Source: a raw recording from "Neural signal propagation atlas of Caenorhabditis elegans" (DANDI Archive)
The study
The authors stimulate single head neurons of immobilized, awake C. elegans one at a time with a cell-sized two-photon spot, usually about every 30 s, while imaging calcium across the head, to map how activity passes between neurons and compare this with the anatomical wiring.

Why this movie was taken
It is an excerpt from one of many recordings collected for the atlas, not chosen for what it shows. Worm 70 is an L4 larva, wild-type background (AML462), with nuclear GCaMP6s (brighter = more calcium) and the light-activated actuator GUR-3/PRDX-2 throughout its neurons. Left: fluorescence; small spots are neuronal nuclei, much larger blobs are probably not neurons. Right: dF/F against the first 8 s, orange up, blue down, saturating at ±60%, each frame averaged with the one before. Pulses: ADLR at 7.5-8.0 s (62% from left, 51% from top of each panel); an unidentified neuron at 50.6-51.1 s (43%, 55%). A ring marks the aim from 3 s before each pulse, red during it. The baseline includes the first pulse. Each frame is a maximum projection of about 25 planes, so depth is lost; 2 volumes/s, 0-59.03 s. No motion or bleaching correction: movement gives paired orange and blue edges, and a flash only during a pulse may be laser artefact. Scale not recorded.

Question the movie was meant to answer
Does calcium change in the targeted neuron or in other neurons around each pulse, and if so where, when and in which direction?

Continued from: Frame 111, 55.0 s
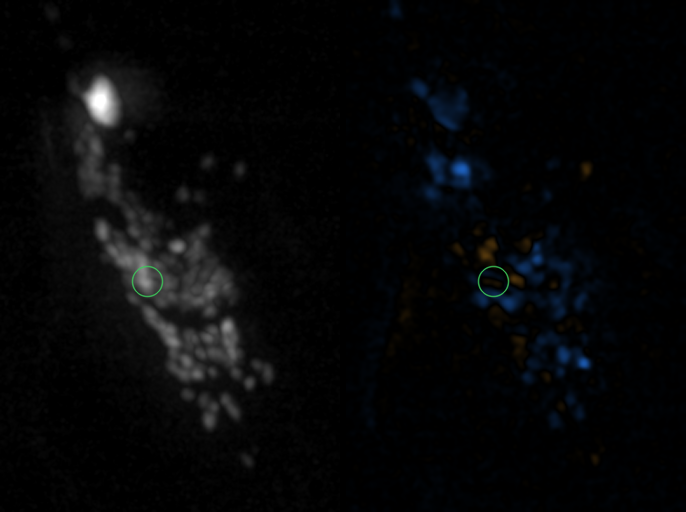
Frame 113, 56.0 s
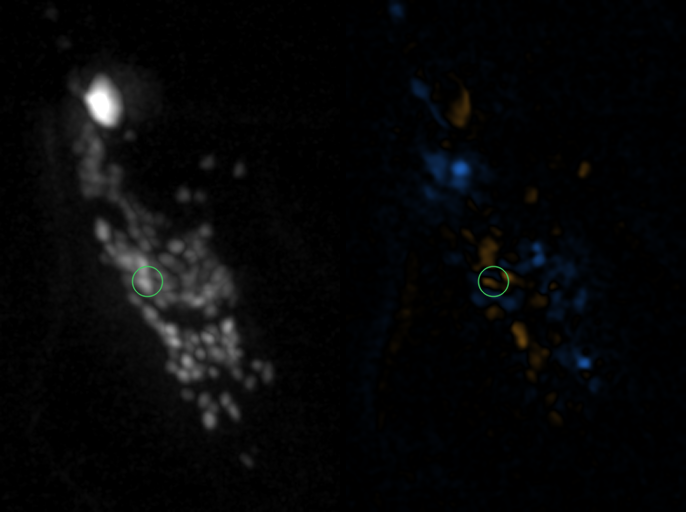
The second targeted neuron continues its slow calcium rise five seconds after its light ended: the nucleus at the aim is now more than a third brighter than just before the pulse. Against the early baseline the gain still looks like a narrow streak bordered by losses, but the brightness it adds is not taken from its neighbours, which are level or rising. Calcium entry driven by GUR-3/PRDX-2 therefore explains it better than nuclei displaced sideways, although a change in depth cannot be excluded.

The gain just beyond the target, toward the large, probably non-neuronal body, has also grown and holds while that body swings from loss to partial gain, so I tied it too closely to focus movement at 55 s. A neighbouring gain on the target's inner side is weaker. Either could be spread from the target, light reaching adjacent cells, or blur from its brightening nucleus.

Presumed anterior-ganglion gains return with the body, including the elongated one, and a second isolated nucleus brightens in the same step, which favours movement there over spread from the target. ADLR stays at rest, and the two low nuclei persist.

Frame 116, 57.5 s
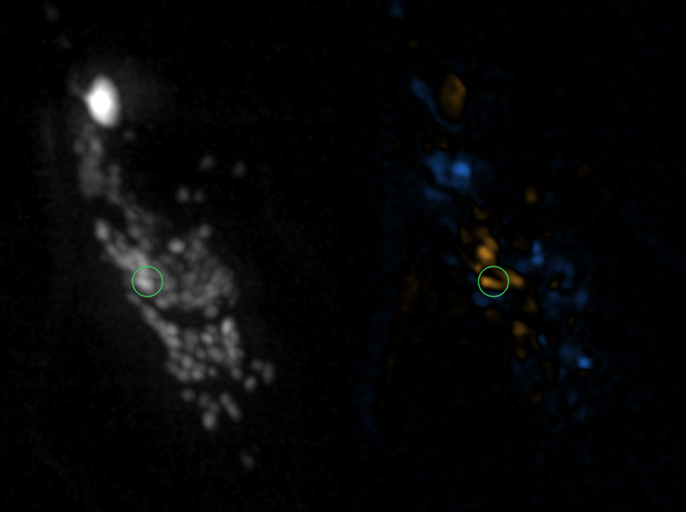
The second targeted neuron is responding: 6.4 s after the light ended its nucleus is about half as bright again as just before the pulse, and the climb has been steady since about 53 s. The nucleus-sized spot at the aim has brightened more than any other in the head over these seconds, and neurons around it have not dimmed to match, so local displacement is no longer the likelier cause. Slow GUR-3/PRDX-2 drive with continuing calcium entry would produce this. One pulse cannot exclude a spontaneous rise that happened to follow it.

The neighbours gain too, on the target's inner side and just beyond it toward the large, probably non-neuronal body, each by about a quarter to a third and rising later than the target. That order fits spread from the target, but light spilling onto adjacent cells, or blur from the target in this depth projection, could give the same picture.

The elongated anterior-ganglion gain weakens while the large body keeps its gain and fills more evenly, so I linked the two too closely. The head may be deforming unevenly, or that neuron's calcium may be falling. The second isolated nucleus fades within about a second, confirming no lasting response there. ADLR stays at rest, and the two low nuclei persist.

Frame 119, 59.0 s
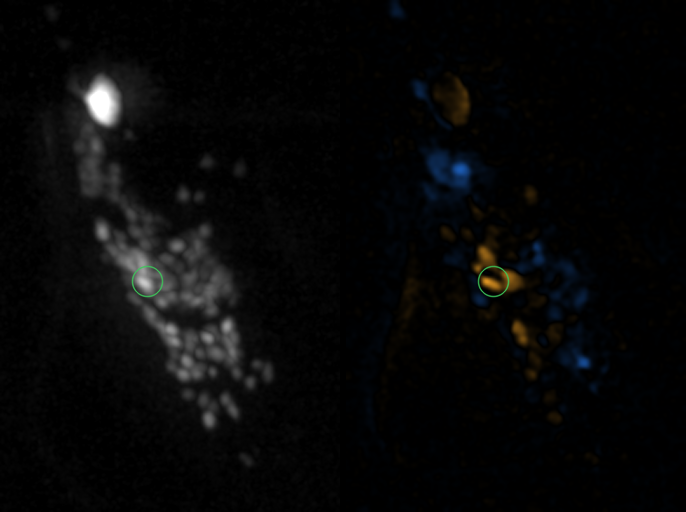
The second targeted neuron keeps raising its calcium to the end of the movie, eight seconds after its light ended. Its nucleus averages about two-thirds above its pre-pulse level over the last second and a half, with no sign of a peak. It stays bright while the large, probably non-neuronal body dims at 58 s and recovers by 59 s, so that quick movement does not drive it. It still runs as a narrow band between losses against the early baseline, but against its level before the light it is a compact gain with no paired loss, as ADLR's was. A late response to GUR-3/PRDX-2 drive is therefore the likeliest reading. Its attribution to the pulse rests on one trial.

The gain on the target's inner side broadens into a wedge, and the group toward the large body holds its gain rather than fading. Neighbours rising together, after the target, are consistent with local excitation, but light spill and blur from the brightening target could also account for them.

The second isolated nucleus returns with the large body, as movement would produce, while the elongated anterior-ganglion gain follows the body only loosely. ADLR stays at rest and the two low nuclei persist. Both targeted neurons have thus gained calcium after their pulses, ADLR quickly and transiently, the second slowly, with no demonstrable spread.

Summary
Light acting on GUR-3/PRDX-2 should depolarise a targeted neuron and let calcium enter, which nuclear GCaMP6s reports with delay. Synapses, gap junctions or peptides could then pass activity to partners.

ADLR was quiet before its pulse at 7.5-8.0 s. Its calcium was rising by 8.5-9 s, just after the light ended, passed the +60% display ceiling by about 10.5 s and held more than double its pre-pulse fluorescence until about 14.5 s. It declined from then on, was a weak remnant by 20 s and had no trace left by 26 s. This slow course probably combines lingering actuator drive, calcium removal and reporter lag. No second rise followed; the nucleus instead settled about a fifth below its starting level.

The second neuron, lit at 50.6-51.1 s, flashed with a diffuse signal that was gone by 52 s. Its nucleus then brightened steadily, by about a quarter at 55 s, a half at 57.5 s and two-thirds at 58-59 s relative to just before the pulse, and was still bright at the end. Neighbours gained less, and later. Elsewhere, many anterior neurons and the large, probably non-neuronal body changed together, mostly reflecting tissue movement.

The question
The movie answers this partly. ADLR clearly responded with a calcium increase, compact and fixed in place, from about 8.5-9 s; it is at the ceiling at 12 s, strong at 16 s and gone by 32.5 s.

The second target probably also responded with a calcium increase, slower and later, from about 53 s. It is slightly low at 50.5 s and still bright at 59 s. Against the early baseline this looks like a streak between losses, but measured against its own pre-pulse level it is a compact net gain that small tissue shifts cannot produce. A spontaneous rise cannot be excluded from one pulse.

No other neuron shows a convincing pulse-linked change. The group near the gap, which surrounds the second target, lost about a quarter of its fluorescence from about 11 to 23 s and recovered by 35-36 s. This is a real local decrease in signal rather than sideways displacement, and inhibition by ADLR is possible but unproven. Uncorrected movement and only one pulse per target mean that weak spread cannot be excluded.

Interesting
1. Two nuclei, one in the cluster near the large body and one on the anterior ganglion's flank, darkened from near the time of ADLR's pulse and kept falling, losing about half their signal by 59 s through many focus swings. They could be neurons that left a higher-calcium state. A small spot beside the large body did the reverse, rising to about 80% near 24-27 s and fading by about 46 s. Confidence is high that these changes are local, moderate that they are calcium, low that ADLR caused them, since the baseline ends at the pulse and any slow drift would appear to start there. A calcium-insensitive red nuclear marker, motion tracking and longer unstimulated recordings would test this.

2. ADLR's calcium kept rising for about three seconds after a half-second pulse, and the second target's for eight. Actuator signalling may outlast light, or calcium entry may sustain itself; the difference may reflect expression or aim. Confidence in ADLR's slow course is high, in its cause low. Varying pulse length, comparing cytoplasmic with nuclear GCaMP, and blocking calcium channels would separate these from reporter delay.

3. Nuclei beside the second target rose after it did, by about a third. This could be local excitation, but light spill or blur from the target is as likely; confidence in excitation is low. Repeated pulses, sham pulses, actuator-free worms and tracked three-dimensional data would distinguish them.

